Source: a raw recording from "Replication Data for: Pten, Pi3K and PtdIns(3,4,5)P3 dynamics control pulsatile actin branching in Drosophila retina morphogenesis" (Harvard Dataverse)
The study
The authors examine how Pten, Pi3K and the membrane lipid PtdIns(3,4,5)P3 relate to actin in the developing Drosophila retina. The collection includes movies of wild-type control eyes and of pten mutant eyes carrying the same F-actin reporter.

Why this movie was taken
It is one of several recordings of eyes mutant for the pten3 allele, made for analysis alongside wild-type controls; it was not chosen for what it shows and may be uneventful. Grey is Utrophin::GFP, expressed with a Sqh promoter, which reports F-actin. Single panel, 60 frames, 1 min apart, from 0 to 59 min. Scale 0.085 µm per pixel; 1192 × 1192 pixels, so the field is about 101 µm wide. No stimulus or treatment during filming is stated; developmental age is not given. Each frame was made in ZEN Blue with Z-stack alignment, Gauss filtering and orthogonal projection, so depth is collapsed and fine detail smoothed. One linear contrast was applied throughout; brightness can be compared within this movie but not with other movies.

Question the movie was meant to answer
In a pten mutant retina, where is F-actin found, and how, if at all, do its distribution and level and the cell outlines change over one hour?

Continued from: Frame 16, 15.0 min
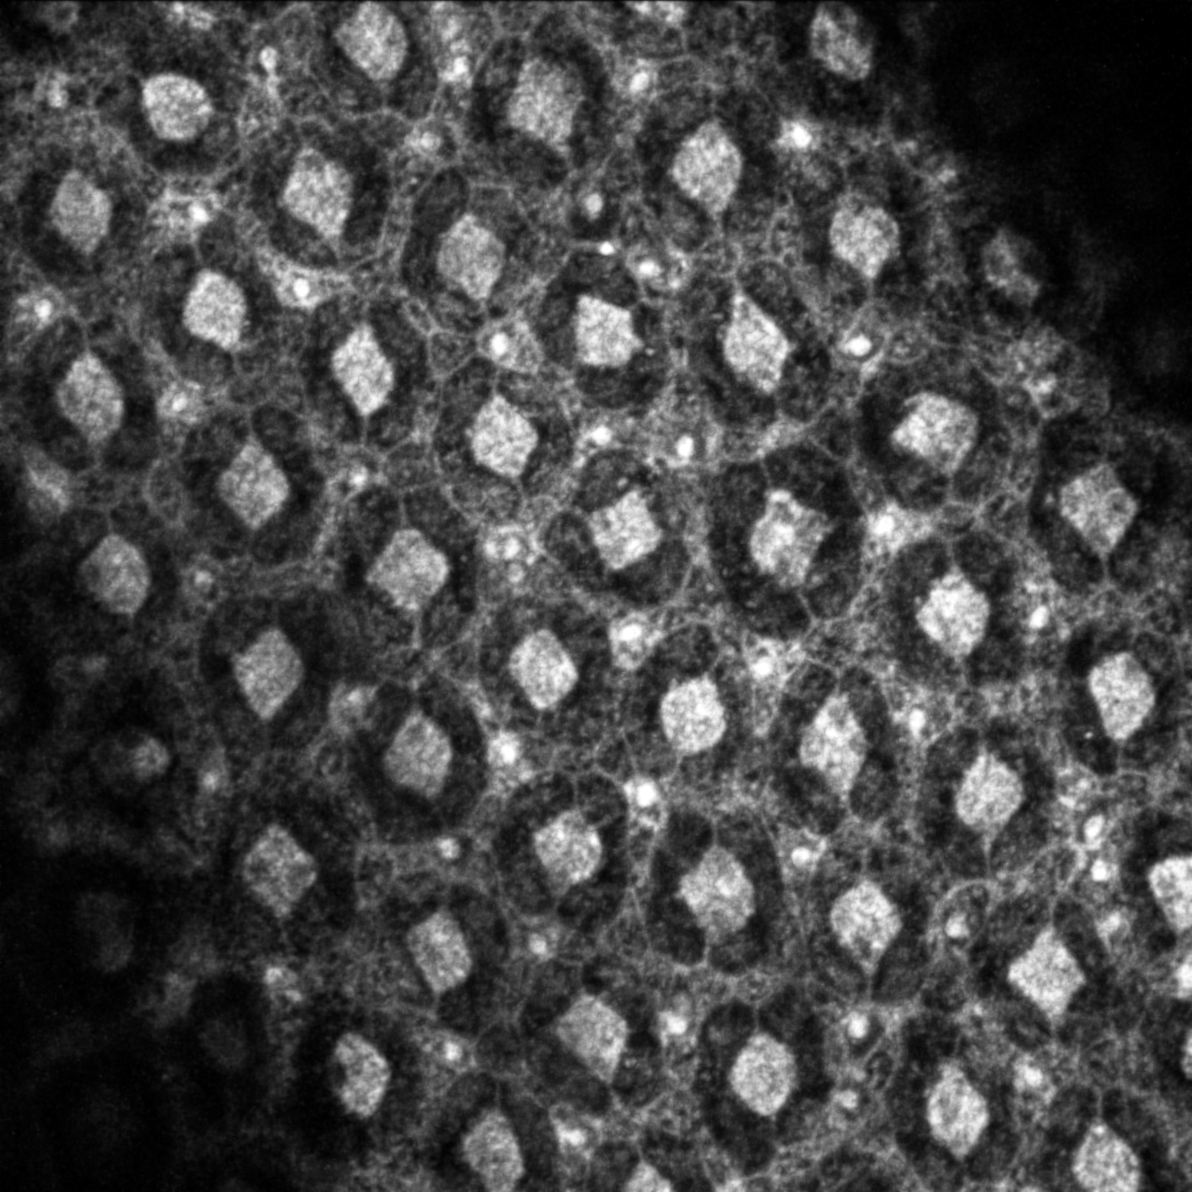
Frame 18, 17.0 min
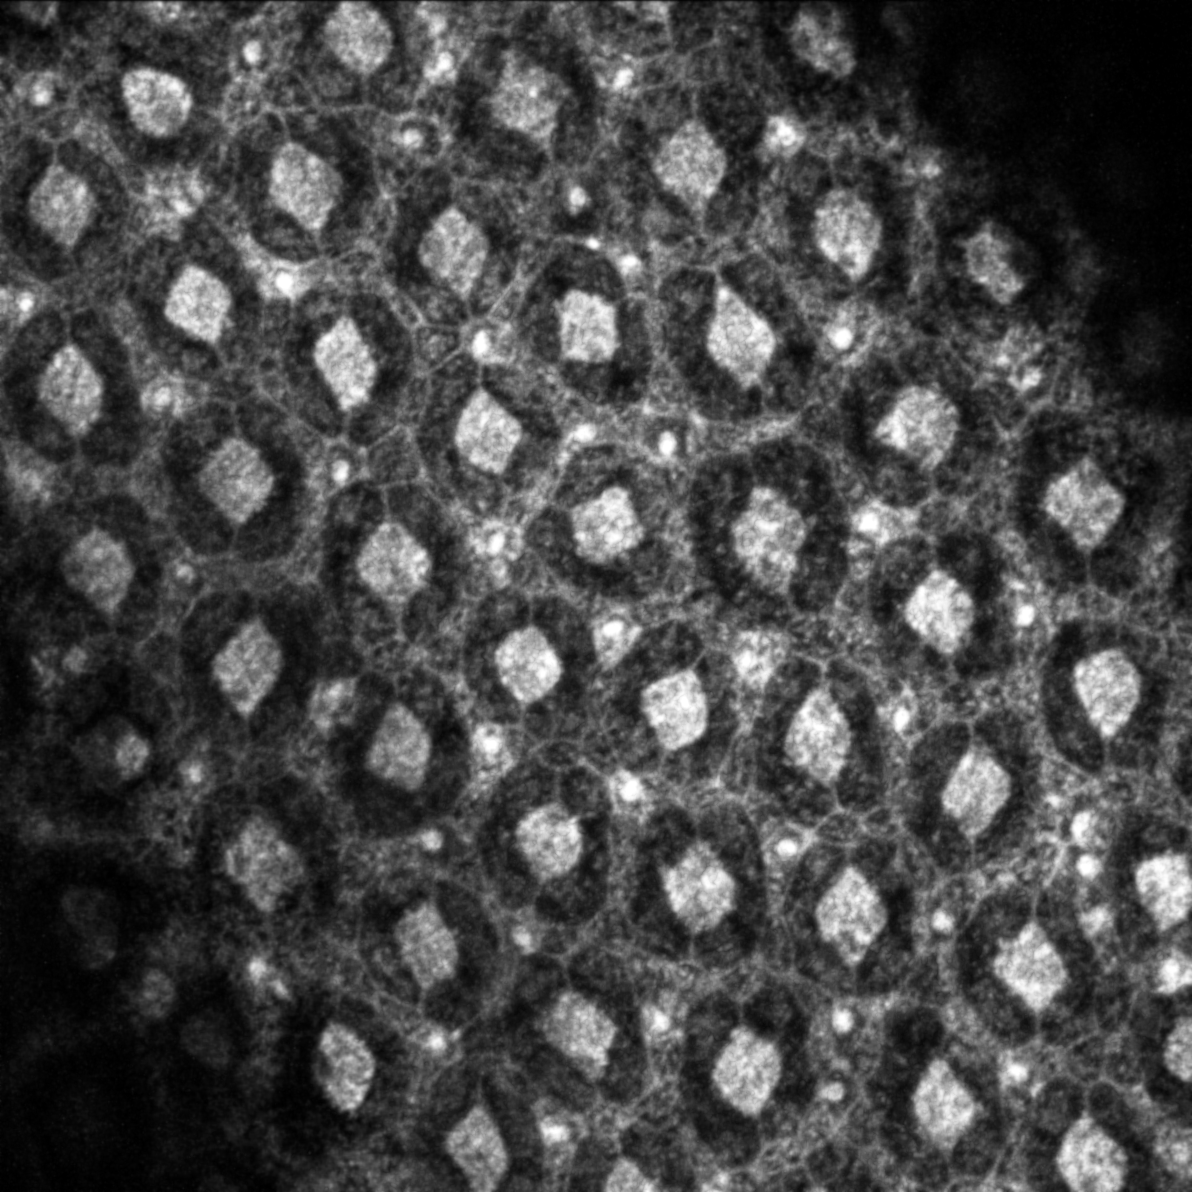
Cone-primary contacts keep relaxing and tightening independently, and F-actin inside one cone group evens out. In the large cone group right of centre, the concentration at the upper pole fades by 17 min and the concave flank fills out, leaving a broad oval. Filament turnover together with falling junctional tension would explain both changes, though tension is not measured here. The narrow, concave-sided group below it likewise fills out into a lens. Between them and to the left, a rounded group does the reverse, regaining a corner at 16 min and straight sides by 17 min. Farther up, a cone group loses its lateral point and becomes squarer, so side corners are also reversible.

In the lattice between these three ommatidia, the probable bristle group's F-actin looks broader with a less distinct core at 16 to 17 min. Its total extent and brightness change by only a few percent, so this is a local rearrangement of a lasting patch, not a new accumulation. Cell arrangement holds.

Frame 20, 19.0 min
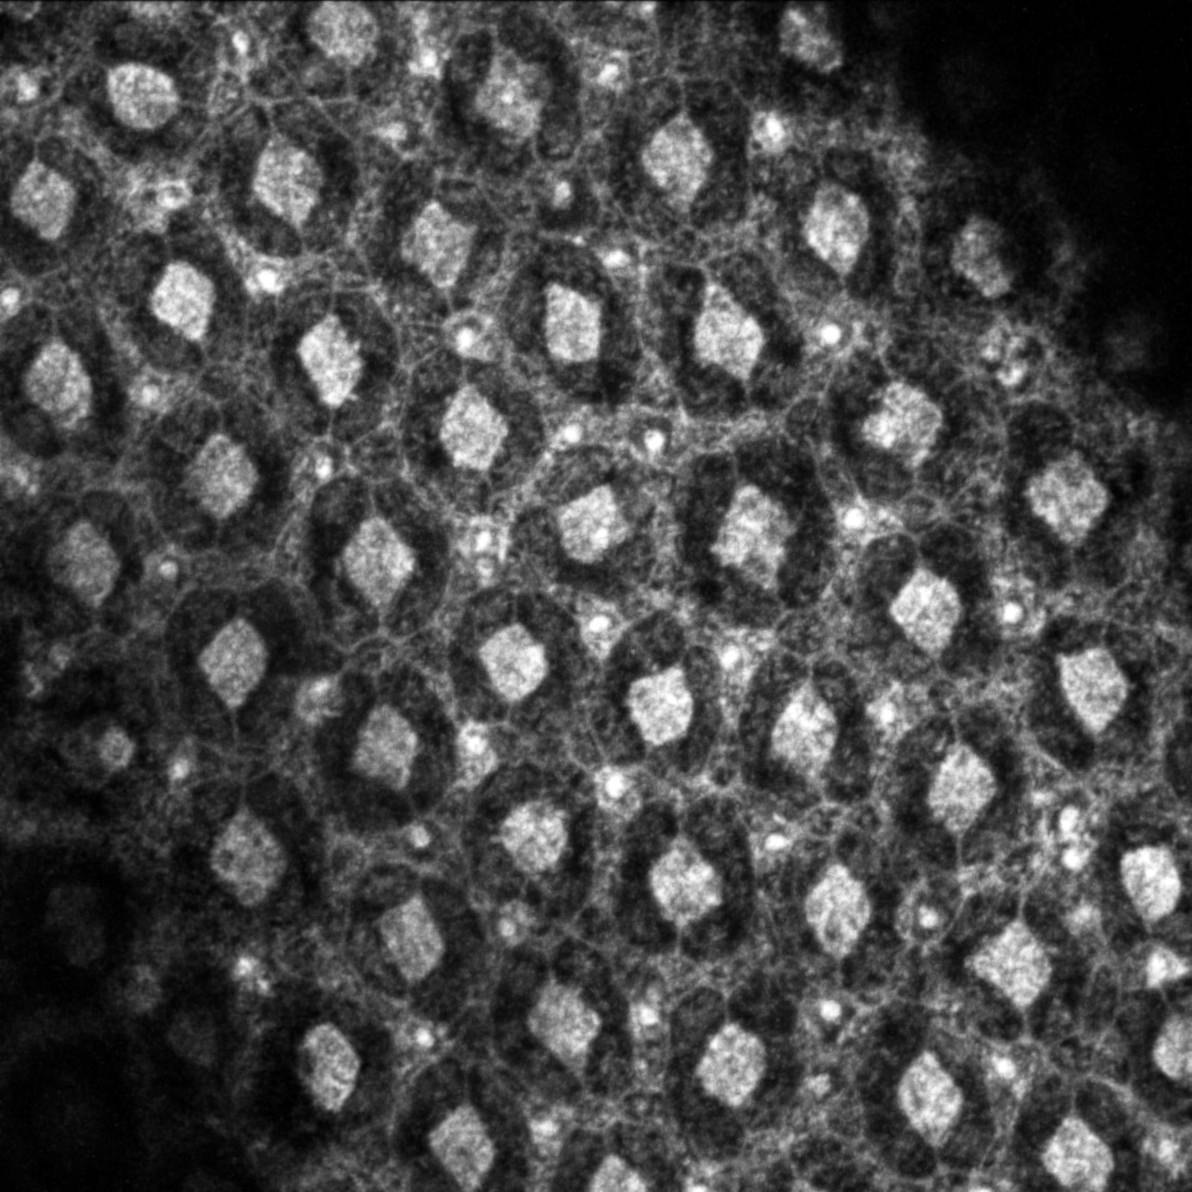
Bristle-associated and lattice cells rearrange F-actin differently at separate sites. At one probable bristle group in the lower right lattice, mesh close to the core clears into a ring by 18 min; by 19 min a rounded outline surrounds the core across an F-actin-poor gap. Cells there have probably relaxed and widened their apices, although cortical meshwork disassembly or a depth change could look similar. The persistent patch below the large ommatidium instead dims slightly around a distinct bright core.

Cone-primary contacts remain unsynchronized. Below and to the right of the large cone group, the rounded group becomes a sharp diamond again by 18 min and holds it, a second sharpening. Two rows farther down, a pointed diamond rounds into an oval, while its lower right neighbour extends a side corner. This favours local, reversible tension over a tissue-wide pull. Cell arrangement holds.

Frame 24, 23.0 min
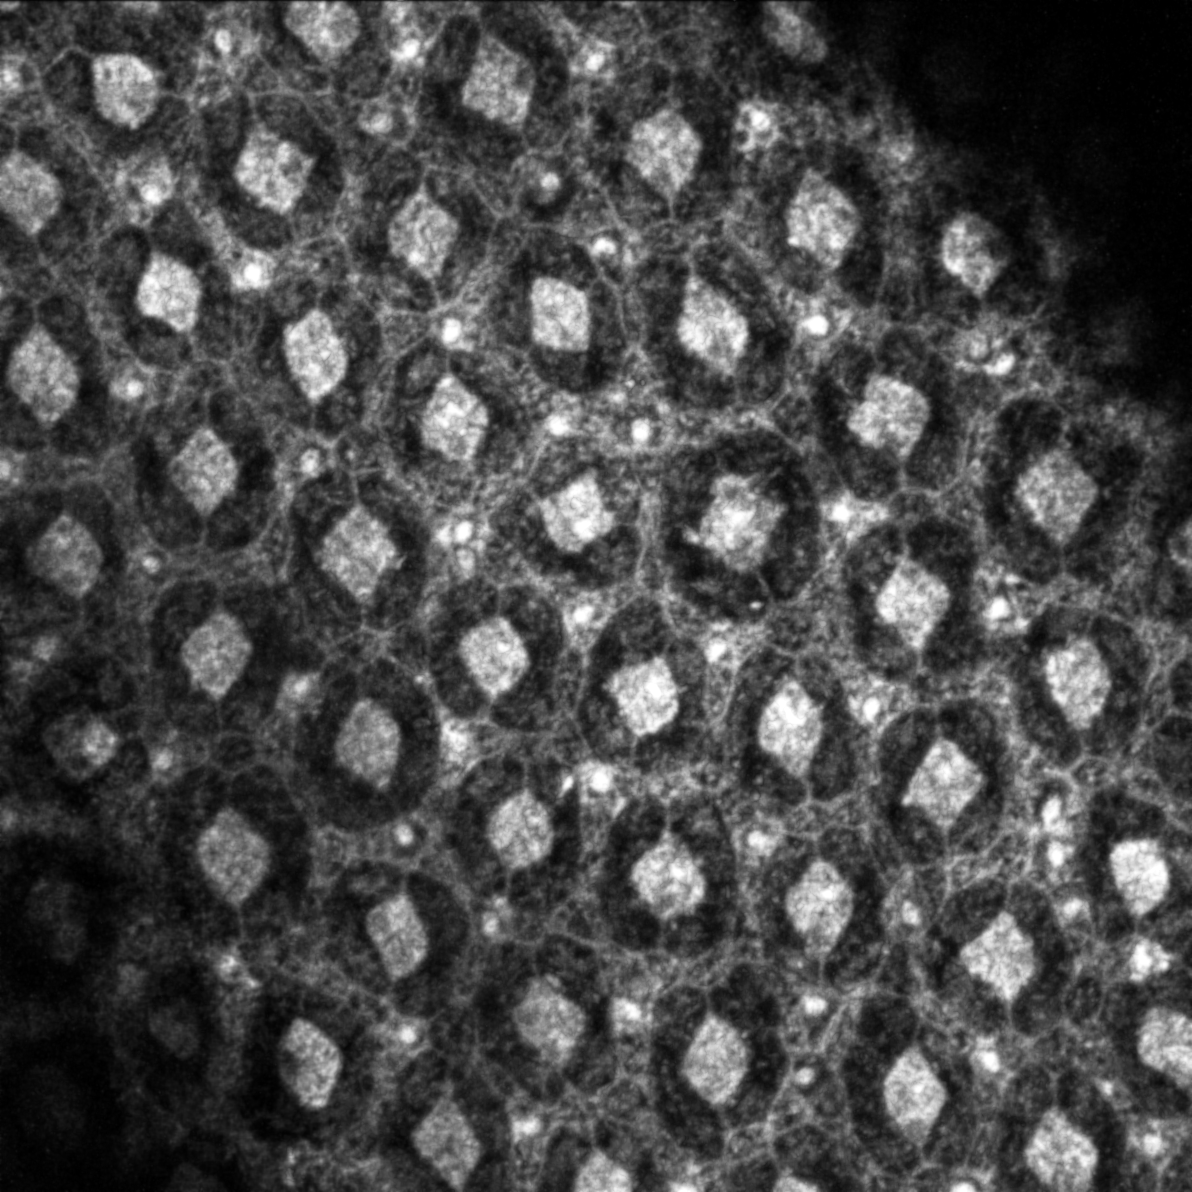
Lattice F-actin at the persistent bristle site now shrinks. The triangular patch below the large ommatidium falls from about 17 µm² at 19 min to about 11 µm² at 22 min, then partly regrows, the first clear loss of actin there. Disassembly or spreading of the adjoining lattice cells could both produce it.

The large ommatidium right of centre, already the largest in view at the start, has enlarged by roughly 7% since about 13 to 14 min, and its left neighbour has shrunk by roughly a tenth. Its primaries form a rounder ring at 22 to 23 min, and strands in the lattice between the two units run nearly parallel, although that strip shows no clear narrowing. Apical area may be passing between the units, but other pairs drift apart as much. The enclosed cone group becomes ragged by 23 min, with short spikes reaching into the primaries; these could be small actin protrusions or local tugs at adhesions, which F-actin alone cannot distinguish.

Other cone-primary contacts remain independent. In the group below and slightly left of it, an upper right corner extends at 20 min, then recedes as the left corner projects by 22 min. Its right neighbour sharpens its lower pole and retains an internal F-actin focus.

The F-actin-poor gap around the lower right probable bristle group has closed, so that clearing was reversible too. Cell arrangement holds.

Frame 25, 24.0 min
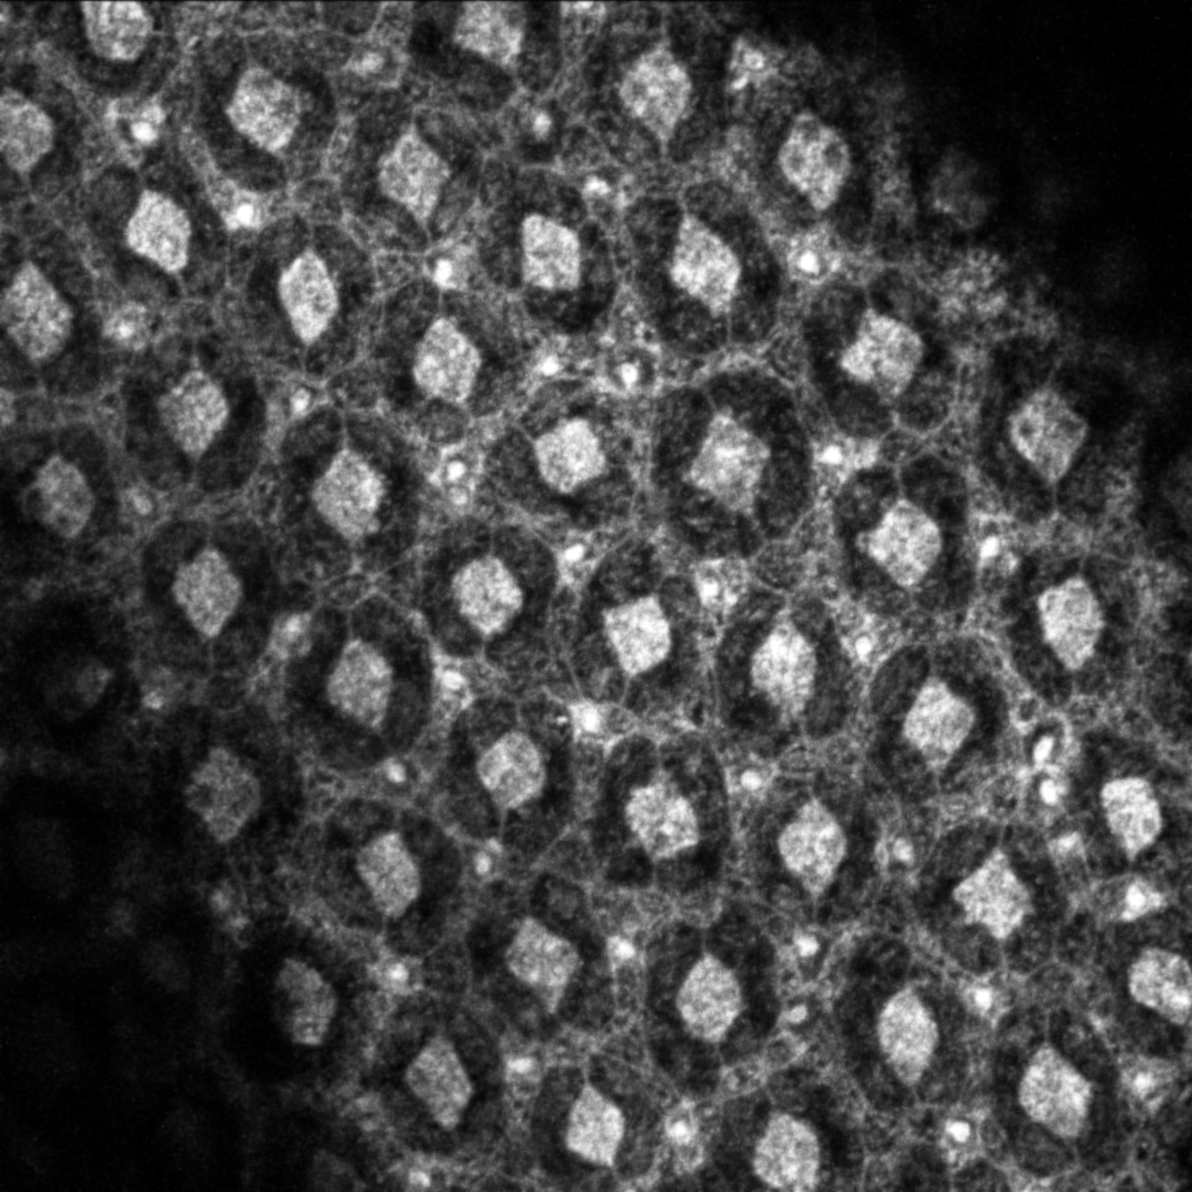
The cone-primary contacts that were ragged a minute ago have now smoothed. In the large ommatidium right of centre, the cone group loses most of the short spikes that reached into its primaries and regains a coherent outline with an upper point. Its left neighbour changes from concave-sided with projecting corners to a compact block. Below and to the right, another group blunts its lower pole. Filament turnover and relaxing junctional tension would explain this. However, the whole tissue jumped about 5 µm without rearranging, its overall signal fell about 6% and its margins dimmed, so a focus change may have hidden some fine projections.

In the lattice, an F-actin-poor ring shows around the core of the probable bristle group above the large ommatidium, resembling the earlier clearing elsewhere, while mesh at the one below broadens into a squarer patch. These opposite changes are harder to explain by one common focus shift and suggest local meshwork remodelling. The large ommatidium keeps its enlarged outline, while the parallel strands in the lattice on its left blur back into mesh.

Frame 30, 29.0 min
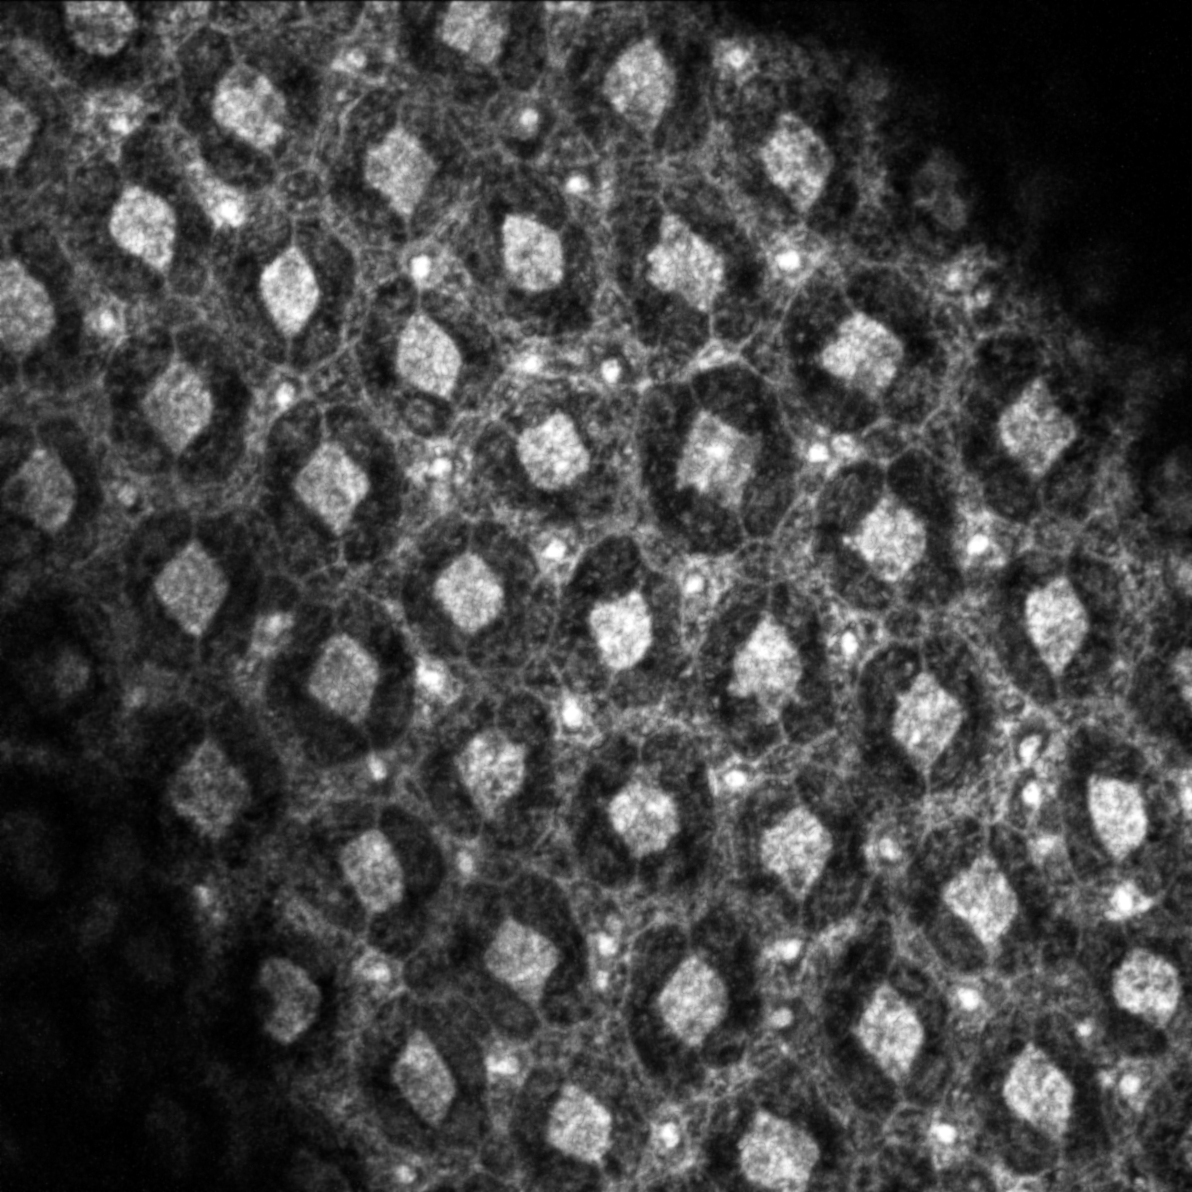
F-actin gathers again at specific sites in and around the large ommatidium right of centre, while its outline stays nearly constant. Its cone group has a bright central focus from 27 min that persists to 29 min, more distinct than earlier ones, so assembly near the cone-cell contacts is probably continuing or recurring. At its upper border, a small F-actin-rich triangle forms by 28 to 29 min where lattice cells meet, probably a contracting or actin-assembling apex. The patch at the probable bristle group below it regrows from about 13 to 18 µm² between 25 and 28 min, a real loss and recovery. The F-actin-poor ring around the probable bristle core above the unit fills by 26 min, then reopens, suggesting repeated local meshwork remodelling.

Cone-primary contacts also alternate. In the ommatidium above, the cone group's left corner projects at 25 min, smooths at 26 to 27 min, and projects again by 28 to 29 min. Lower in the field, a blunt group sharpens into a diamond while an angular one rounds. Below the large unit, the primary region above one cone group becomes rounder and poorer in F-actin, perhaps as its cortical mesh disassembles. Cell arrangement holds.

